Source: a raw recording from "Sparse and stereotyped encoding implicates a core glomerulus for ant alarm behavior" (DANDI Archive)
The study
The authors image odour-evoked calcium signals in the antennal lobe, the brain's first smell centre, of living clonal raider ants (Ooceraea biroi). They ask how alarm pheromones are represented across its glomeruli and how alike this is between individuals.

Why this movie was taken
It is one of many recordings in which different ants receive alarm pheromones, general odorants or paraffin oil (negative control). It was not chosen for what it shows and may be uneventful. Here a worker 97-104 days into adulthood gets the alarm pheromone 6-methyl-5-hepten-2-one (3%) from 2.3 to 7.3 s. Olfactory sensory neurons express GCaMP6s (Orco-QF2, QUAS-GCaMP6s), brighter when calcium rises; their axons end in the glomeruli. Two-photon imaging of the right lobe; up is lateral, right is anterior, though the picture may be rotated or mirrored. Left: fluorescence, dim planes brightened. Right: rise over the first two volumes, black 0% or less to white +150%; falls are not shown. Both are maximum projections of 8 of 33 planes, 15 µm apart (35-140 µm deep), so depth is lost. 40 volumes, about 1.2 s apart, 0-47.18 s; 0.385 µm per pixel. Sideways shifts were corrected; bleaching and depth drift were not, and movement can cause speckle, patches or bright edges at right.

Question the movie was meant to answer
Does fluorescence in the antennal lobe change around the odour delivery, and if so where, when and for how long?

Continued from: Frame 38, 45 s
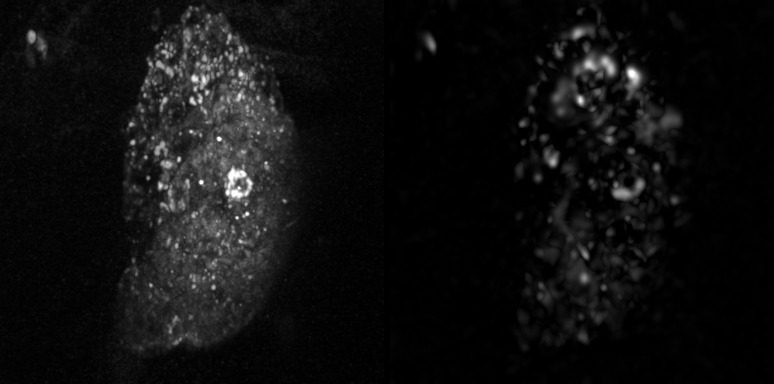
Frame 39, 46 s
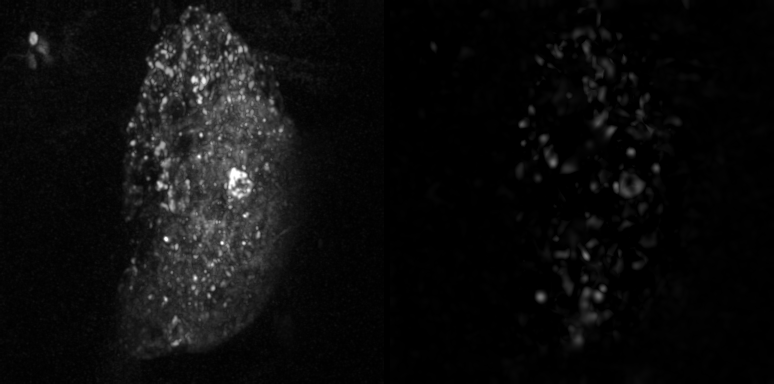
The brain has probably swung back toward its baseline depth, about 39 s after 6-methyl-5-hepten-2-one ended, and the central clump again keeps part of its rise. Within one volume, the sensory terminals of the lateral lobe lost the anterolateral patch, the arc and the smooth area behind it, and the soft anterior rise also went. The clump closed from a hollow ring into a lopsided mass, its crescent became a weak, even ring, and the cluster behind the lobe lost its rise. These are displacement effects, and some posterior-margin puncta kept their rise, so the return is incomplete.

The posterior medial soft spot and its anterior neighbour have returned, the first after only one dim volume. Repeated returns now separate two kinds of signal. The lateral terminals rose during delivery, but they rose as strongly or more so long afterwards and vanish with each return, so they follow position. The central clump has stayed raised at every depth since 11 s, which is best explained by a slow, lasting response of one glomerulus, with movement changing its apparent strength.

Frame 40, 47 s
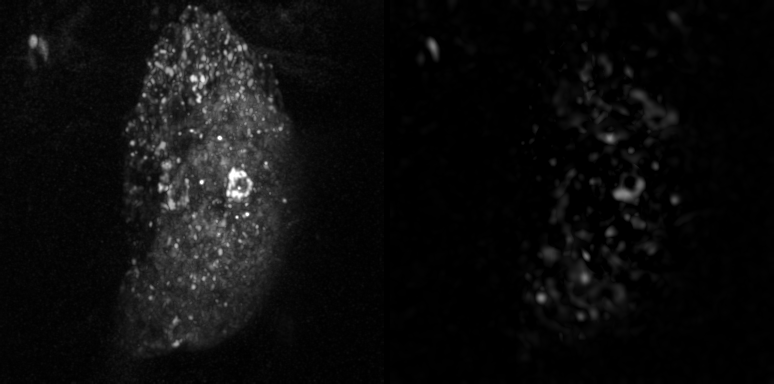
The brain has probably moved away from its baseline depth once more as the recording ends, about 40 s after 6-methyl-5-hepten-2-one stopped. Within one volume, the central clump opened from a lopsided mass into a hollow ring, and its weak rise became a strong medial crescent. Sensory terminals now resemble the pattern at 36 s: a lens-shaped patch lies lateral to the clump, the curved band near the posterior clump and the soft spot medial to the varicosity have returned, and the cluster behind the lobe has strengthened. Puncta along the posterior margin faded as these appeared, and such exchanges fit new sampled planes better than calcium entry. The anterolateral patch has not come back; only a soft loop lies near the anterior margin.

The posterior medial soft spot held while the clump opened, so spontaneous activity or a tall structure could explain it. The clump's terminals end the recording still brighter than they began, despite bleaching elsewhere, so their probable response to the pheromone has outlasted the 5 s odour by at least half a minute.

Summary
In this antennal lobe, Orco-expressing sensory axons from the antenna end in glomeruli, where calcium entry releases transmitter onto the lobe's neurons. GCaMP6s reports that calcium only in the sensory terminals. Two processes overlap here. First, the brain probably moved repeatedly between a few depths, perhaps pushed by muscles or gut: the lobe-wide pattern rose at 4-5 s, collapsed by 10 s, returned at 12 s, collapsed at 15 s, held from 16 to 22 s, rearranged at 23-25 s, returned from 27 to 31 s and then alternated with near-baseline states until 47 s. Each large change took about one volume, and neighbouring varicosities swapped places. Second, terminals of the central clump, probably one glomerulus, brightened from about 8-11 s, reached a plateau near 16-20 s and stayed raised to the end, even when the rest of the lobe returned close to its starting appearance. That is probably a slow, lasting response to 6-methyl-5-hepten-2-one.

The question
Yes, probably, in very few places. The central clump began to brighten around 8 s, about 6 s after the stated onset, was clear as a ring at 11 s, and at 33, 38 and 44 s was still about a quarter brighter than at the start relative to the rest of the lobe. A second recording of this ant with the same odour shows a similar slow rise there. With 4-methyl-3-heptanol the ant shows the same lateral displacement pattern, but this clump does not brighten and its medial neighbour responds instead, also from 8 s. A patch at the medial end rose from 10 s, peaked near 15 s and faded gradually by about 20 s; it may be a second, briefer response, but the repeat recording does not show it. The anterolateral patch, its arc and the smooth area behind them also rose during delivery, but they came and went with movement until 45 s, so they are not evidence of a response. Sparse activation agrees with work on other alarm pheromones in this ant [PMC11265976]. Movement makes the size of the response uncertain, and no paraffin-oil trial was compared.

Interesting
1. The responding clump is a hollow ring (25, 47 s), brightest medially. Sensory terminals may line a glomerulus's rim and leave a core for other neurons. I am fairly sure of the hollow shape and moderately sure that it is one glomerulus. A finely spaced stack with synaptic and projection-neuron labels would test this.

2. The clump's signal outlasted the 5 s odour by more than 30 s. Odour lingering on the antenna, sustained firing or slow calcium clearance could each do this; residual depth drift may add to it. Repeats with paraffin oil, a calcium-insensitive red marker and recordings from the antenna would separate these.

3. The posterior medial soft spot was absent at 33 s, appeared at 38 s and lasted to 47 s, weakest at 45 s. It came too late to follow the odour. It could be spontaneous activity in a few axons or a tall structure at a shifted depth. Fast volumes with close planes would tell.

4. A bright cluster with a thin process lies behind the lobe (0 s), although sensory neuron bodies are in the antenna. It may be labelled brain cells or a stray axon bundle; I am unsure which. Nuclear and neuronal stains, with tracing of the process, would identify it.

